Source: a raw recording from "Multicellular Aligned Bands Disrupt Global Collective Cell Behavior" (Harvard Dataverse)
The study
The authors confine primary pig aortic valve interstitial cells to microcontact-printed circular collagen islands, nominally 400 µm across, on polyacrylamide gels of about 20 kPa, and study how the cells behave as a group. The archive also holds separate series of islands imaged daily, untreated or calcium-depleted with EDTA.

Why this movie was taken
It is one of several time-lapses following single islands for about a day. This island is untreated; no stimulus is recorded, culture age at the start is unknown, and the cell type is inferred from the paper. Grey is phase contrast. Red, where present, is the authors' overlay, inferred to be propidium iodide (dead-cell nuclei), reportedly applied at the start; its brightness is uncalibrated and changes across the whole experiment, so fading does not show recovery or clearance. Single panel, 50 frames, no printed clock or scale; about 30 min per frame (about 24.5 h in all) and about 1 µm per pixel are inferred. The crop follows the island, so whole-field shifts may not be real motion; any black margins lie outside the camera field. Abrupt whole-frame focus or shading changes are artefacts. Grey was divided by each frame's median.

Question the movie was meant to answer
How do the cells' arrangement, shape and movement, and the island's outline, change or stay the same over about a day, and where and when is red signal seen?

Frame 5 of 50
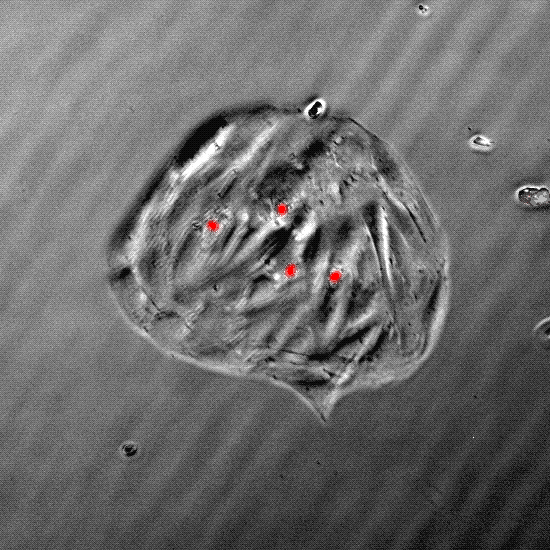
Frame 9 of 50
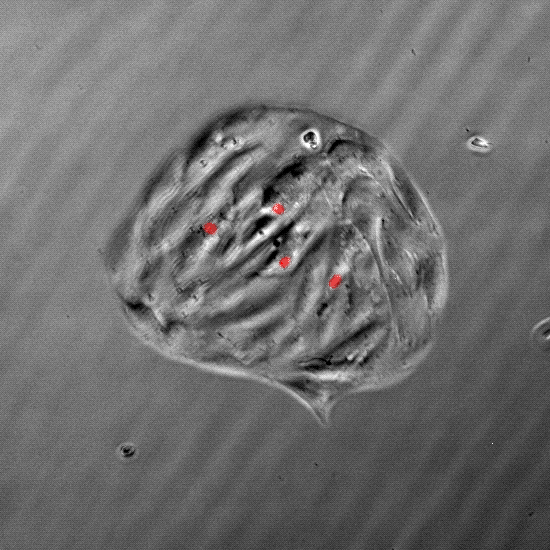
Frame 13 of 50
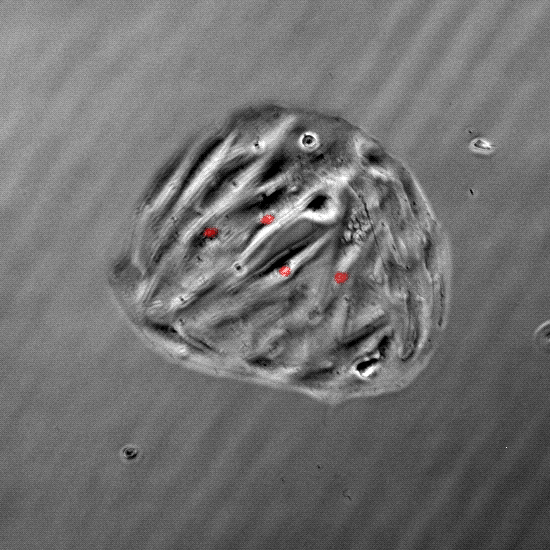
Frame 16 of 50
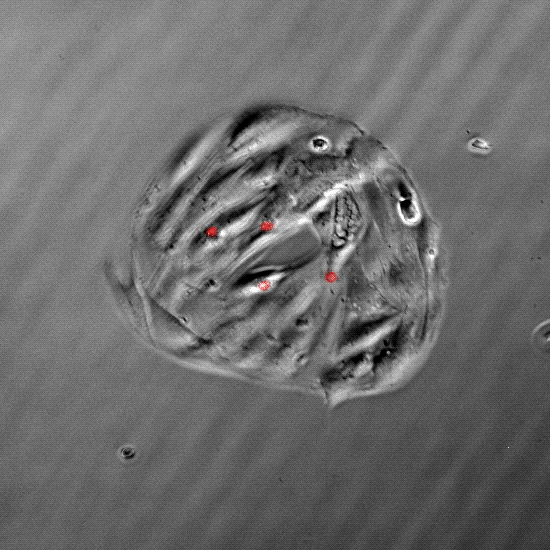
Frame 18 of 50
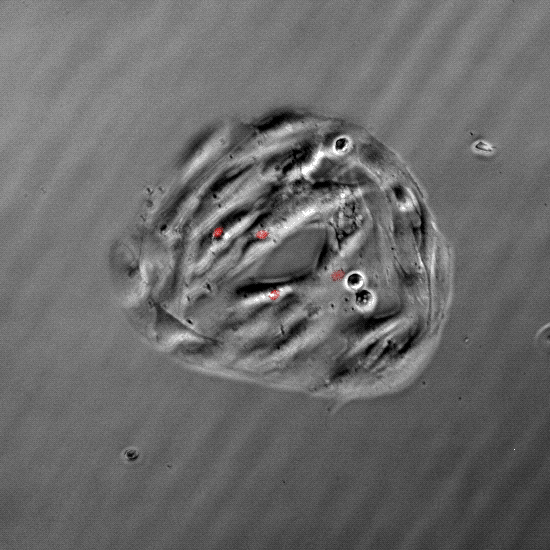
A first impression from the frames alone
One round body may travel clockwise along the rim for most of the day. The notes treat the early round body at the top and the late round cell at the right rim as separate. In the sheets, a round body can be followed by small steps. It is at the rim (3-6), just inside the top (8-15), along the upper-right rim (16-30), and at the right rim (31-41), turning oval by 43. From about frame 13 it covers roughly a quarter of the perimeter with little backtracking, while debris on the gel stays put. The marked dead nuclei in the interior moved back and forth instead. Inference: the rim carries a slow persistent current, or this cell crawls along the edge. Identity is least certain at 24-26 (contrast change) and 31-33 (other round cells nearby).

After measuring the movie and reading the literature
One round cell travels along an island's rim
On one small patch of pig heart-valve cells, a single rounded body stays traceable for about 20 hours and moves, mostly in the middle 9 hours, about a quarter of the way round just inside the edge, while the cells around it drift the same way more slowly, so whether it is carried or moves itself is undecided.

Two tests come first. Nothing in the data can show whether the body crawls or is carried, and the closest available test, whether its neighbourhood moves with it, came out partly against my first reading.

Seen: one body in one of four movies. A compact round body at the top of the island can be followed by eye in every frame from 3 to 43, about 20 h at the inferred interval. Registered on debris fixed to the gel, its steps are 1-21 px; in 37 of 40 links the nearest rival bright feature is at least 32 px away. An unseeded linker found frames 3-17 and 24-43 as separate tracks but broke between, so frames 18-23 rest on seeded positions and visual continuity.

It moves 234 px clockwise, 22-23% of the perimeter, 10-47 px inside the outline. It hovers until frame 15, moves about 10 px per frame from 15 to 33, then slows to 4.5. It dims at 42-43 and is gone at 44. It shows no visible red, which does not prove it alive.

Untested or undecided: the cause. In a ring around the body, with round bodies masked, texture also moved clockwise: 2.8 px per frame (SE 1.2) over 40 of 40 links against 4.75 for the body. In the fast phase it moved 3.7 against 8.7; late on, 6.0 against 3.1. Whole-rim texture drifts weakly clockwise, and a bottom-rim particle moved clockwise for five frames and then stalled. Against a current, a fixed sector with round bodies masked showed almost no net drift, and steps of ring and body barely correlate (0.16-0.21). All these measures are noisy, with null biases of 1-2.5 px per frame.

Could processing produce it? Crop-following cannot, because debris was registered. The focus inversion at 26 changes contrast but not position. Sampling at about 30 min could hide a swap, least excluded at 18-23. Choosing a path because it looked directed weakens the p value of 0.003.

Sister islands showed no obvious repeat in sampled frames, but the automatic search missed visible bodies there, so that is not a measured absence. Their rims drift anticlockwise or hardly at all, so four islands show no common handedness.

My reading (about 50%) is a loosely attached rounded cell within a weak local drift, adding motion of its own; passive carriage is close behind (about 40%). The nearest paper opened, PMC8478414, tracks boundary cells on similar discs; what remains is a single event. The source paper could not be opened.

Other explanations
(1) Passive carriage by a slow clockwise rim stream (about 40%). FOR: local ring drift is clockwise, +2.8 px/frame (SE 1.2; confident links 30 of 40: +2.5, SE 1.1), against a mispaired-frame null of -2.5 (SE 1.9). Whole-rim texture drifts +1.1 to +1.3 px/frame in 71% of frame pairs, less (+0.5) deeper. A small particle near the bottom rim moved about 28 px clockwise in f28-33. AGAINST: the fixed-sector measurement, with round bodies masked, was +0.05 (SE 0.41) and +0.72 (SE 0.45) overall, and -2.3 (n 39) and +0.3 (n 45) in f16-33; the bottom particle then stalled (f34-41); ring and body steps hardly correlate. Fixed-sector and body-centred tests disagree, so the current is neither established nor excluded.
(2) Swap of bodies (about 5%), most possible at 18-23, where the unseeded linker broke.
(3) Stage or crop drift: excluded by debris registration.
(4) Mitotic cell: unlikely; round for about 20 h with no daughters seen.
(5) Floating debris or a dead cell: attachment is suggested by 41 frames on the island, but dead versus live is untested.

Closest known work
Nearest opened: PMC8478414 (passages read): fibroblasts on 344 um circular prints; 3T3 boundary cells align circumferentially and most REF 2c boundary cells stay on the periphery, with cells tracked. Same: spindle cells on a disc staying at the edge. Differs: no single rounded body followed along the rim in the passages read. Left as new: only this one tracked event. PMC10942803 (passages read): C2C12 on ring prints, alignment handedness and organelle positions that appear to correlate with border migration direction; no rounded body in the passages read. PMC9943890 (opening of abstract only): collective rotation of T84 colonies. PMC8854302 (opening of abstract only): model of edge currents in circular confinement. PMC10334361: could not be opened.

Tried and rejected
A greedy peak tracker jumped onto texture and was discarded. The first debris coordinates were at sheet scale and were redone. Unmasked sector flow of about +2 px/frame fell to near zero when round bodies were masked; I first took this as evidence of no current, but the body-centred ring test found clockwise drift, so that statement is withdrawn. Shuffled-frame nulls are biased by up to -1.3 px/frame in a check and -2.5 (SE 1.9) in a check. An imposed roll of +5 px was read as +3.7 to +4.6. The bottom-rim particle, first described as showing no sustained current, moved 28 px clockwise in five frames before stalling. Four of four PI-marked nuclei moved net 5-26 px over paths of 32-93 px in frames 1-20, agreeing with 'back and forth', but in other frames and places. An automatic search for similar bodies in sister movies failed its own visible case.

